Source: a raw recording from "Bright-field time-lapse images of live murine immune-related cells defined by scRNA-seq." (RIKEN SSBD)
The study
Single live mouse cells were filmed in bright field, then isolated by an automated cell picker and profiled by single-cell RNA sequencing, which gave each cell its type. One set covers three cell lines (T cell, leukemia, hematopoietic progenitor), the other primary blood CD4+ T, CD8+ T and B cells.

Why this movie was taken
It is one of many recordings in a collection that pairs label-free images with sequencing-defined cell types. This cell was assigned to the hematopoietic progenitor line; the lines were apparently imaged as a mixture (inferred from the file name). No treatment, stimulus or control is recorded; medium, temperature and substrate are unknown. Nikon Ti2-E, 20x objective, greyscale transmitted light, one focal plane. Brightness is optical contrast and depends on focus; there is no reporter. 30 frames, 1 min apart, 0 to 29 min. The field is a 32 x 32 µm crop, enlarged 4x to 0.08 µm per pixel, with fixed contrast and no averaging. The crop appears to be re-centred on the cell in each frame (inferred), so travel across the dish cannot be read. Nobody chose this movie for an event; it may be uneventful.

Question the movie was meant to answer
What do the outline, size and internal texture of a live cell of this type look like in bright field, and do they change over 29 min?

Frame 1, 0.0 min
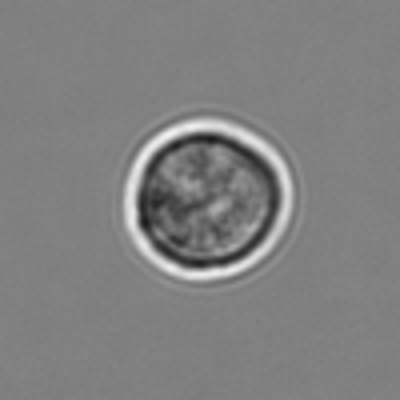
This is a single mouse hematopoietic progenitor-line cell, a type that grows in suspension and, in general, has a large nucleus, a thin shell of cytoplasm and a contractile actin-myosin cortex under its membrane. Cortical tension pulls an unattached cell toward a sphere, while pumps and channels hold its volume by balancing ions and water. Progenitors of this kind divide often and can also bleb, polarize or crawl, so half an hour of filming could catch a shape change, a division or a death, or simply a resting cell. No stimulus is recorded, so the movie tests how stable the cell's outline, size and texture are when left alone.

At the start the cell is rounded and intact, about 11 to 12 µm across, with a continuous, sharp refractile edge that argues for a sealed membrane. The cortex is not pulled into a perfect circle: one shoulder is flattened and the opposite flank bears a slight corner, probably reflecting uneven cortical tension or slight protrusion. The cell puts out no clear bleb, lamellipod or trailing uropod. Its interior is mottled, presumably by organelles and chromatin of differing refractive index, but without a label the nuclear boundary cannot be traced. I see neither a cleavage furrow nor a convincing metaphase plate, so interphase is likely but unproven.

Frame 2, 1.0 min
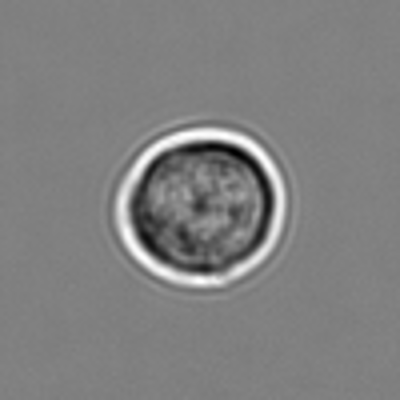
The cell is reshaping without measurably changing size. The shoulder that was flattened has rounded out, while a different flank is now flatter, leaving a broad, blunt bulge beside it and a small notch in the lower margin. A living actin-myosin cortex can do this within a minute, since cortical actin typically turns over within a few tens of seconds [PMC6080608], letting tension fall in one patch and rise in another. An unattached cell can also turn in place, but that would not explain this change well: the flat stretch has moved about a quarter turn or more around the rim, while the corner has barely moved and the interior pattern hints at a turn of only 10 to 20 degrees.

The mottling has also rearranged, which fits organelle movement, some turning, or a different optical slice; the stronger edge contrast suggests some focus change. The diameter holds near 12 µm and the edge stays continuous, so volume control appears intact. The notch is too shallow and one-sided to call a cleavage furrow.

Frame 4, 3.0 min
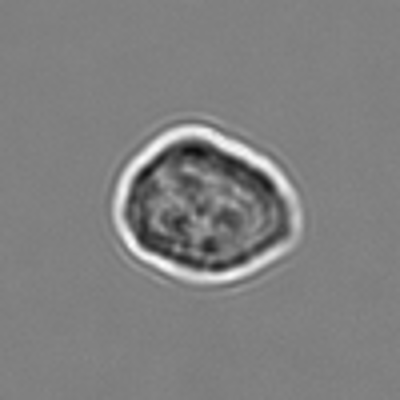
The cell is now actively deforming: within two minutes it goes from nearly round to angular, then lengthens along one axis. By 2 min several blunt corners separate flattened or slightly dented flanks. By 3 min the cell body spans about 13.4 µm by 10.1 µm, with one flank drawn inward and a blunt corner pushed out at one end. Turning alone cannot explain this, which strengthens the cortical reading in my last note. Probably, actomyosin contracts in some patches while pressurized cytoplasm, or local actin growth, pushes out weaker ones.

The protruding end has a fainter rim, perhaps because it is thinner or tilted, although that side of the cell is somewhat paler in the earlier frames too. It is too broad and angular for a classic round bleb, and one corner does not establish a crawling front. The projected area has not fallen and the edge stays continuous, so shrinkage or lysis is unlikely. The mottling has coarsened and shifted, as cytoplasmic flow or a new focal slice could produce. No paired equatorial furrow appears, so cytokinesis is not supported.

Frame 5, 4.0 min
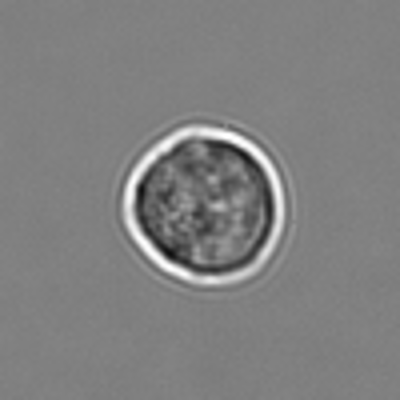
The cell has pulled its protruding end back in and rounded up within a minute, so the elongation was a brief, reversible deformation and not the start of lasting polarity or crawling. The body goes from about 13.4 by 10.1 µm to nearly equal axes of about 11.4 by 10.7 µm. The blunt corner is now a smooth arc, while the opposite side keeps a faint dent and flattened stretches. Probably, actin-myosin tension evened out around the cortex, returning cytoplasm to the cell body. An elongated cell tipping toward an end-on view could look similar.

The projected area is about 7% smaller, but a cell that rounds up also gets taller, so this need not mean water loss. The continuous edge argues against rupture. The mottling is finer and more even, as organelle redistribution or a new optical slice could produce. Mitotic rounding usually takes longer, and no chromosome plate is visible to support it.

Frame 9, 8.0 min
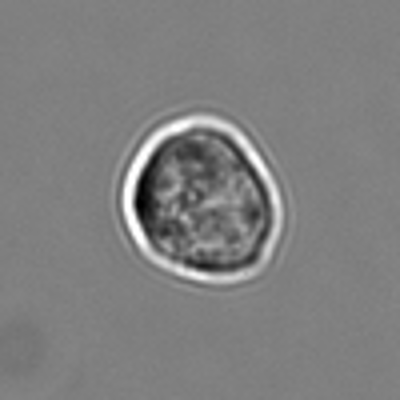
The cell keeps remodelling its cortex, minute by minute, without settling on a front and rear. Its upper margin dents at 5 min and fills out into an oval by 6 min. The long axis swings to a new direction at 7 min, and by 8 min the cell is angular, about 12.3 by 10.4 µm, with flattened flanks and a blunt corner beside a small indentation. Contractile patches probably form and relax at changing sites, displacing cytoplasm without sustained protrusion.

The coarser granules stay mostly on one side, opposite a smoother region, while the outline changes. This weakens simple in-plane rolling as the main cause, though tilting remains possible. Organelles may be gathered beside an off-centre nucleus. At 7 min, streaks fan toward the granular side, perhaps organelles aligned on microtubules or surface folds, but they do not clearly persist. With a continuous edge and no paired furrow, the cell shows neither lysis nor cytokinesis.

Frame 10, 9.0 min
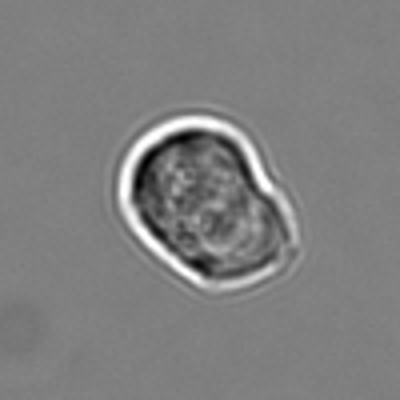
The cell now makes its strongest deformation so far, pushing a broad lobe out from one end while the cortex draws in beside it. Within a minute it goes from a rounded triangle to roughly 14 by 10 µm, with a distinct concavity where the lobe meets the larger, rounder body. Probably, actomyosin tightened at that shoulder and pressurized cytoplasm moved into a weaker region, although local actin growth could also drive the lobe.

The lobe's rim is fainter and breaks up at a small pointed tip, as a thin or tilted edge would. The interior keeps its texture and contrast, so rupture is unlikely. Coarse granules remain mostly in the main body, while curved bands surround a rounded feature toward the lobe, possibly the nucleus, a vacuole or folded membrane. The opposite flank is straight, not indented, so this looks more like transient polarization than cytokinesis. One frame cannot show whether it becomes a lasting front.

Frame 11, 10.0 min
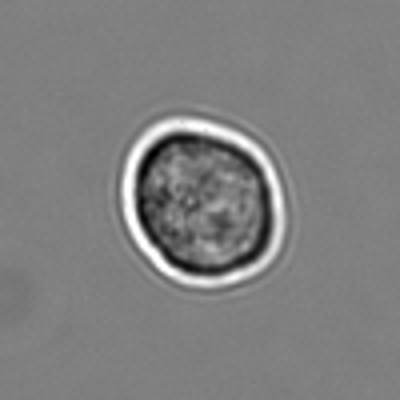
The cell has drawn its lobe back into the body within a minute, so the strongest deformation so far was transient and did not become a lasting front. The outline shortens from about 14 by 10 µm to roughly 12 by 11 µm, and the deep concavity gives way to a convex flank. The lobe's faint, broken rim is now a continuous edge with fairly even contrast, which supports an intact membrane and a thin or tilted tip at 9 min. Probably, a re-formed actomyosin cortex pulled the lobe in as tension relaxed at the shoulder, although tilting could contribute.

Loss of the concavity also argues against cytokinesis, because a working furrow would normally deepen. Shallow dents on the lower flanks suggest that tension remains uneven. Coarse granules still lie mainly opposite the smoother side, so the cell may keep some internal asymmetry while its outline changes. The curved bands have faded, favouring transient folds or a focal effect over a stable vacuole.

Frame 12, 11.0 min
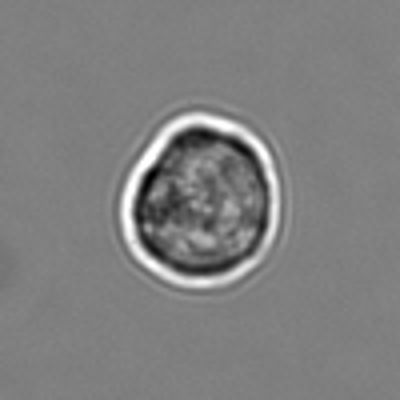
The cell starts another local deformation, raising a low, blunt bulge at its upper end while the cortex flattens and dents on the adjoining left flank, which was convex a minute ago. The bulge's other side slopes away smoothly, so the cortex is clearly drawn in on one side only. Probably, actomyosin tightened at this shoulder and let pressurized cytoplasm push out the end beside it, although local actin growth could do the same. The cap looks darker and less granular than the body, as a small cytoplasm-filled bulge that excludes larger organelles might, but a tilted surface could also darken it.

The dent on the lower left flank has filled out, so contraction seems to have shifted sites. The dark granular patch stays on the left, which argues against simple in-plane turning. Overall size remains about 12 by 11 µm with a continuous edge, giving no sign of swelling, shrinkage or rupture. A single dent does not form an equatorial furrow.

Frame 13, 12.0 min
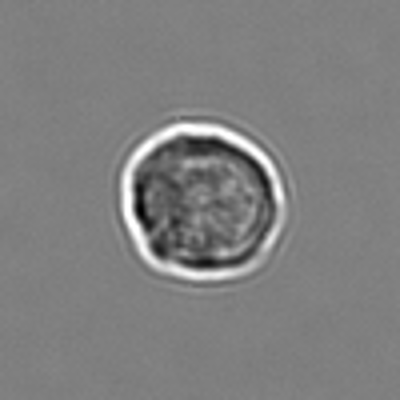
The cell has withdrawn its upper bulge and filled the dent beside it, so this deformation also lasted only about a minute. The body shortens along the bulge's axis and widens slightly, to about 12 by 10.8 µm, as expected if cortical actomyosin pulled the cap in and cytoplasm moved back under the flanks. Tilting could add to the effect. Tension probably remains uneven, because a small blunt corner now sits at the lower left, with a shallow dip beside it.

Curved bands have appeared just inside the lower right rim, where the edge is fainter. They could mark a nuclear border, a membrane fold or a thin, sloping margin, and some may be optical fringes. Fine streaks run toward that side, recalling those at 7 min, but I cannot identify them as microtubules. The dark granular patch is less distinct, with coarse material now toward the lower left. The continuous edge and lack of paired furrows still argue against lysis and cytokinesis.

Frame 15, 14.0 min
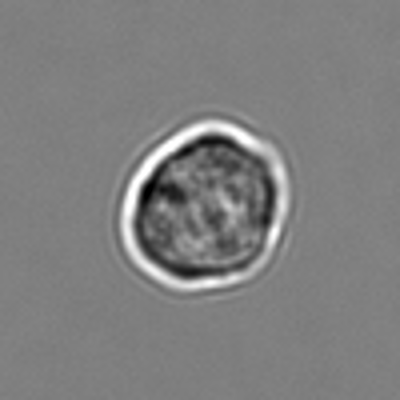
The cell both turns in place and keeps shifting cortical tension, and its long axis swings again without setting up a lasting front. Between 12 and 13 min the interior pattern probably rotates about 40 degrees clockwise in the plane, and the curved band moves with it from the lower right rim to the bottom. Its outline also changes: at 13 min it spans about 12.4 by 10.6 µm and is five-sided, with a blunt upper apex between two straight flanks. By 14 min it has shortened sideways and extended toward its lower-left margin, while a new notch sets off a low shoulder at the upper right. Actomyosin probably tightened along the flanks and at the notch, pushing cytoplasm toward weaker stretches, though tilting could contribute.

The apex persists through both frames, so not every deformation relaxes within a minute, but it does not grow into a lobe. The band's movement with the cell suggests a real fold or internal boundary; it fades by 14 min, so a lasting nuclear border is not established. Coarser mottling and a dark patch near the upper-left cortex could reflect organelle movement or a new focal slice. The notch has no opposing partner, so cytokinesis remains unsupported, and the edge stays continuous.

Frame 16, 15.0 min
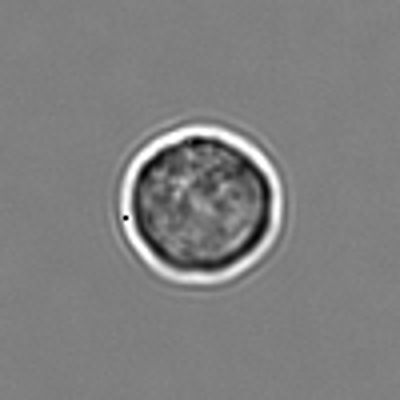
The cell has relaxed into one of its roundest shapes so far, losing the upper apex, the upper-right notch and the low shoulder beside it within a minute. The body is now about 11.4 by 10.9 µm, its rim nearly even all round, with only slight flattening on the upper-left and lower flanks. Probably, actomyosin tension evened out around the cortex and cytoplasm flowed back under the former dents, as at 4 min; a tilt toward an end-on view could contribute. The apex lasted about two minutes and did not become a front.

The projected area is about 7% smaller, but rounding makes a cell taller, so this need not mean water loss. The dark patch near the upper-left cortex has dispersed or left focus. Coarser mottling now lies mainly in the upper half, opposite a smoother region, so internal asymmetry may outlast the shape changes. The sharp black dot on the rim looks like a pixel artefact, not a membrane pore. Neither a furrow nor a chromosome plate makes this mitotic rounding.

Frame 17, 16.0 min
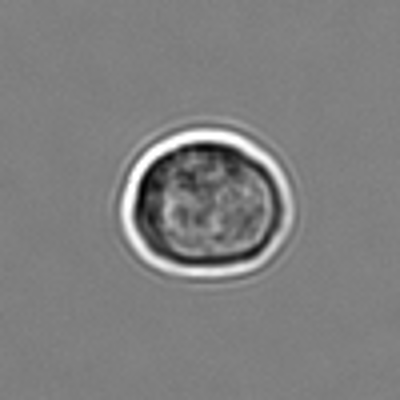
The cell leaves its rounded state within a minute, drawing in across its top-to-bottom axis and lengthening sideways to about 12.1 by 10.2 µm. The projected area hardly changes, as expected if the cell redistributes its cytoplasm at constant volume. Actomyosin probably tightened along the flattened lower margin and at a shallow dip on the upper right, pushing cytoplasm toward the right end. That end's rim is paler, but the same side is the palest in most earlier frames, even when the cell is nearly round, so this alone does not show a thin protrusion. Evenly spread tension therefore again lasted only briefly.

A darker crescent now lies inside the left cortex, bounded by a curved bright band that encloses a broad, paler, mottled region. This could be cytoplasm beside a large nucleus, but a tilted surface or new focal slice could give the same band. The darkest mottling stays in the upper half, so some internal asymmetry persists. The dip has no clear partner on the lower margin, so cytokinesis remains unsupported, and the continuous edge argues against lysis.

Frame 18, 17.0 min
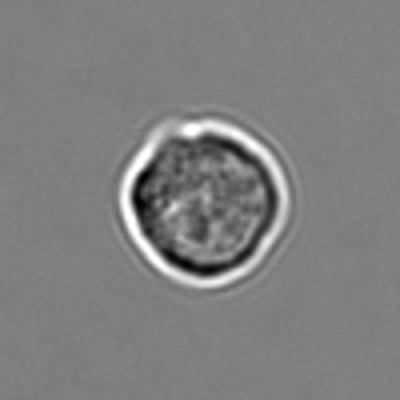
The cell reverses its sideways elongation within a minute and pushes out a small new protrusion at its upper-left margin. The body expands along the axis that had drawn in, reaching about 11.8 by 11.2 µm, and the flattened lower margin becomes a blunt apex between straight flanks. Actomyosin probably relaxed there and tightened along the flanks, with a shallow dip on the lower right.

The protrusion is a low shoulder 2 to 3 µm wide with a very faint rim, beside a bright spot and a slight inward step. It could be a small bleb where the cortex weakened or a thin actin-driven ruffle, and the spot may be a fold at its edge. The faint rim resembles the tip at 9 min, which regained a continuous edge, and here it lies on a side where the rim is normally strong. The interior keeps its contrast, so rupture is unlikely.

The curved band beside the left crescent has broken up into granules and short streaks, weakening its reading as a nuclear border. The projected area is about 6% larger, but flattening or tilting could explain that without swelling.

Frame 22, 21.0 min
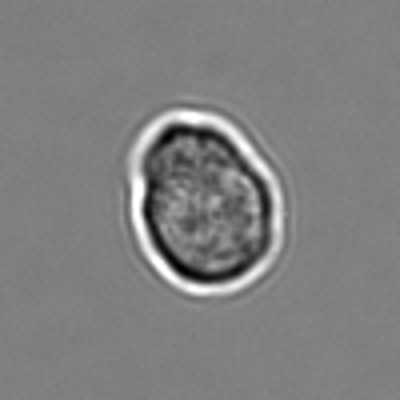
The cell first resorbs its small protrusion, then makes another large deformation. At 18 min the protrusion lies nearer the top because the cell has probably turned by about 15 to 20 degrees, carrying its interior pattern the same way; the faint rim is set between two bright spots, with darker material at its base. By 19 min only a small step remains, and by 20 min the edge is nearly even around a smooth oval. That sequence fits a small bleb recovering its cortex and being pulled in, as blebs in other cells expand for roughly 10 to 30 s and retract over 1 to 2 min [PMC4632591], though a ruffle remains possible.

Between 20 and 21 min the cell lengthens to about 13.4 by 10.3 µm, pushing a broad lobe toward the upper left. Actomyosin probably tightened at a left-flank notch and along the shallowly dented upper-right flank, driving cytoplasm into the lobe. These indentations roughly oppose each other, but they are unequal and off-centre, and no separated chromosome masses are visible, so a cleavage furrow is unlikely. The lobe's mostly well-defined rim and retained internal texture argue against lysis.

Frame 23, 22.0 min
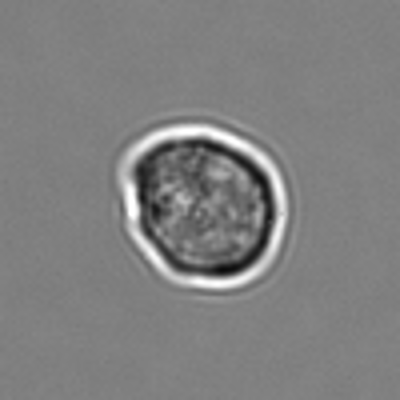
The cell shortens its broad lobe within a minute and turns slightly as it does so, so this large deformation, like the one at 9 min, does not become a lasting front. The body goes from about 13.4 by 10.3 µm to 12.5 by 10.8 µm and is still oval. Outline and interior pattern both rotate by about 15 to 20 degrees counterclockwise, so part of the apparent shift of the lobe toward the left is the whole cell turning. The dented upper-right flank fills out into a gentle convex curve. Probably, tension eased at that flank while actomyosin pulled the lobe in, returning cytoplasm to the wider body. Since the opposed indentations did not deepen together, cytokinesis is now less likely still.

Recovery is uneven. A blunt shoulder with a fainter rim remains at the upper left as the lobe's remnant, above a bright stretch of edge and slight step near the former notch, and the lower-left flank has straightened. The cortex there is probably still under tension, or has become so. Dark granules now sit just inside the left cortex, perhaps organelles carried by the returning cytoplasm or brought into focus. The continuous edge and retained texture argue against lysis.

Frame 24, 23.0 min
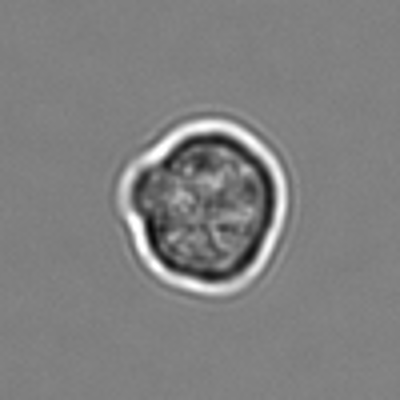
The cell has turned the shoulder left from its last lobe into a distinct rounded bulge on the left flank, about 5 µm wide and set off by an upper notch and a lower step. The bulge reaches little farther out than the shoulder did, while the upper-left cortex goes from convex to concave. So the cell probably made it largely by actomyosin drawing in the neighbouring cortex, with pressurized cytoplasm holding the weaker patch out. A bleb fits its smooth dome and fainter rim, but actin growth or tilting could contribute.

Mottled texture runs through the bulge's neck without a visible boundary, so its cytoplasm is probably continuous with the body. The rest of the cell lengthens slightly from top to bottom as the lower-left flank fills out and the lower right straightens. Streaks again fan through the lower half, as at 7 and 12 min, possibly folds or aligned organelles. The edge remains continuous, and the one-sided bulge does not suggest cytokinesis.

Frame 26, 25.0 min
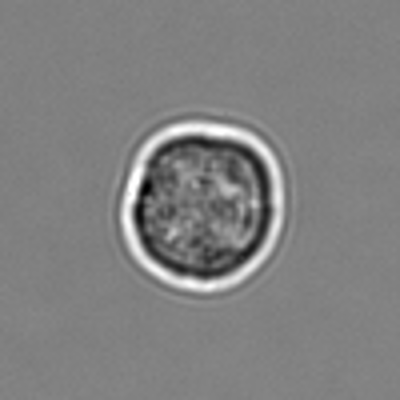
The cell has resorbed its left-flank bulge within a minute and then rounded up, so the shoulder left from the 21-min lobe has also failed to become a lasting front. By 24 min both the bulge's neck and the concavity above it are gone, leaving an oval about 12.5 by 10.6 µm with straightened top and left margins. Probably, a rebuilt actomyosin cortex pulled in the bleb-like patch, and the returning cytoplasm filled the body along its longer axis. By 25 min the oval relaxes to about 12 by 11 µm, as tension evens out, though tilting could contribute. The cell probably also turns by about 20 degrees clockwise in each of these minutes, so some of the swing in its long axis is rotation.

Tension is still not uniform: the upper-left flank is slightly flattened beside a dark spot under the cortex, near the former bulge. Faint kinks at top and bottom are too shallow to call a furrow. The fanned streaks fade and curved bands appear inside the right rim, favouring folds or focal effects over fixed structures. The continuous edge and retained texture argue against lysis.

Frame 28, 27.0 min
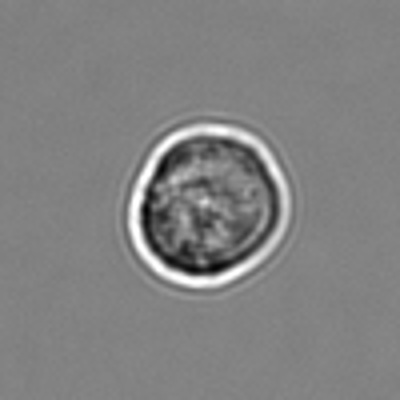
The cell leaves its near-round state, then partly relaxes, so even cortical tension is again brief. By 26 min the outline is angular: the upper-left and upper-right flanks have flattened, a blunt corner stands out on the right, and a small step marks the lower-right margin. Probably, actomyosin tightened along these stretches and pressurized cytoplasm held out the corners between them. By 27 min the step is gone and the corner is softer, leaving a rounded triangle of about 11.8 by 10.8 µm. Its projected area falls by about 6%, from a slightly high level held since 21 min; rounding out of plane or tilting could explain that without water loss. The upper-left flank stays straight throughout, so contraction may last longer there than at the step.

The lower-right rim is now straighter, with a bright band just inside it, as at 12 min; its paleness is usual for that side, so a sloping margin or focal fringe is likelier than a nuclear border. Coarse streaks return to the lower left, opposite a smoother upper right, consistent with recurring internal asymmetry. The continuous edge and absence of a paired furrow still argue against lysis and cytokinesis.

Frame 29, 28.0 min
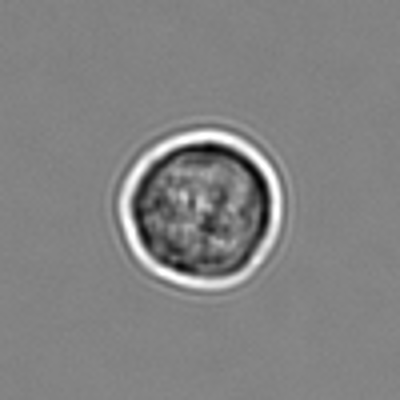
The cell rounds up again within a minute, so the triangular shape was as brief as the earlier ones. The outline is now about 11.3 by 10.9 µm, one of the roundest of the movie; the right corner has softened into an arc, and the upper-left flank, straight since 26 min, has begun to curve outward. That sustained contraction has therefore probably eased as actomyosin tension evened out, though tilting could contribute.

Tension is still not uniform. The lower-left flank has straightened, and the straight lower-right rim has given way to a slight dip above a rounded lower shoulder, so the cell has probably shifted its contraction to new sites. The bright band inside that rim has largely gone, which again favours a sloping margin or fringe over a nuclear border.

The lower-left streaks have given way to finer mottling, as organelle movement or a new focal slice could produce. The small area decrease fits rounding without water loss. The edge stays continuous, and neither a paired furrow nor a chromosome plate supports division.

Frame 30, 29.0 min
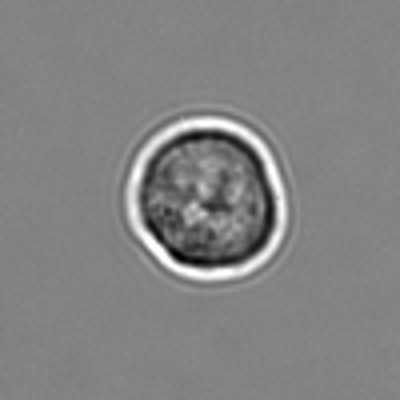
The cell ends the movie still remodelling its cortex. The lower-left flank, straight a minute ago, is now shallowly dented, so contraction there probably strengthened while the lower-right dip filled out into a smooth curve. The upper-left flank has finished rounding, whereas the upper-right flank has flattened above a blunt right shoulder. Actomyosin probably tightened at these two flanks and pushed cytoplasm along the axis between them. Part of the interior pattern keeps its orientation, which argues against a large turn, though slight tilting could contribute.

The dent and the flattened flank roughly face each other, but they are unequal. The short dark bar near the centre, where a dark patch already lay, is too small and irregular to call a metaphase plate, so division remains unsupported.

At about 11.7 by 10.7 µm, the cell is close to its starting size, with a continuous edge and mottled interior. Over 29 min, it therefore kept its volume roughly steady, as far as one plane can show, while its outline changed repeatedly without a lasting front, division or lysis.

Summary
This progenitor-line cell probably sets its outline by balancing internal pressure against tension in its actin-myosin cortex. Where tension is even the cell rounds up. Where it is uneven, drawn-in flanks push cytoplasm into weaker stretches. That mechanism is inferred from shape, since nothing is labelled here; in another suspension cell, DT40 B cells made to contract by removing microtubules, myosin and active RhoA do gather at the drawn-in sites [PMC2705188].

The cell began nearly round (0 min), turned angular and elongated by 3 min, then rounded at 4 min. It repeated this pattern throughout. Its three largest elongations were at 3 min (13.4 by 10.1 µm), 9 min (13.6 by 9.9 µm, with the deepest concavity) and 21 min (13.4 by 10.3 µm); each was largely withdrawn a minute later. It also made small bleb-like protrusions at 17–18 and 23 min and resorbed them. Near-round states at 4, 15, 25 and 28 min were brief, and at 29 min its lower-left flank was dented again. The cell probably also turned in place by about 15 to 40 degrees in several one-minute steps (12–13, 17–18, 21–22 and 23–25 min). No deformation became a lasting front. I saw no convincing division, lysis or sustained size change.

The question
The movie answers the question partly. The outline is clear: a continuous refractile edge, nearly round at 0 and 15 min, lobed at 9 and 21 min, and bulged or dented at 23 and 29 min. It changes reversibly, often within one frame. Size is fairly clear in projection: about 11.8 by 11.0 µm at the start and 11.7 by 10.7 µm at the end, with an area between about 95 and 106 µm² and no lasting trend, but one plane cannot give volume.

Texture is mottled throughout and rearranges between frames, yet organelle movement cannot be separated from turning, tilt or focus, and no nuclear border can be traced. Two other cells assigned to this line, filmed with similar contrast, also reshape repeatedly and bear more distinct knobs or blebs, but both are smaller (about 70 to 75 µm²). Repeated reshaping may therefore be common in this line, while size and protrusion style vary; three cells cannot define what is typical.

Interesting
1. The elongations at 3 and 9 min pointed the same way, and the 21-min lobe pointed roughly opposite. The cell may try to polarize, or cortical tension may oscillate, without anything to stabilize a front. Confidence is low with three events, and because the cell turns, directions in the dish need not be directions in the cell. Longer films with labelled actin and myosin, with and without adhesive substrate or chemokine, would test this.

2. Several protruding ends had faint rims that later became continuous. The lower-right rim is the palest in most frames, probably an optical bias that weakens the reading at 3 and 9 min, but the faint rims at 17–18 and 22–23 min lay on the normally strong side. These could be thin or cortex-poor membrane regaining actin, as in blebs, which in other cells retract over 1 to 2 min [PMC4632591]. Confidence is moderate for transient protrusion, low for mechanism. Faster imaging of membrane and F-actin, plus myosin inhibition, would separate blebs from ruffles and tilt.

3. Coarse material often lay opposite a smoother region (5–8, 15–16 and 27 min), though its side varied. Organelles may gather beside an off-centre nucleus that shifts or turns. Confidence is low; nuclear and mitochondrial dyes with z-stacks would test it.

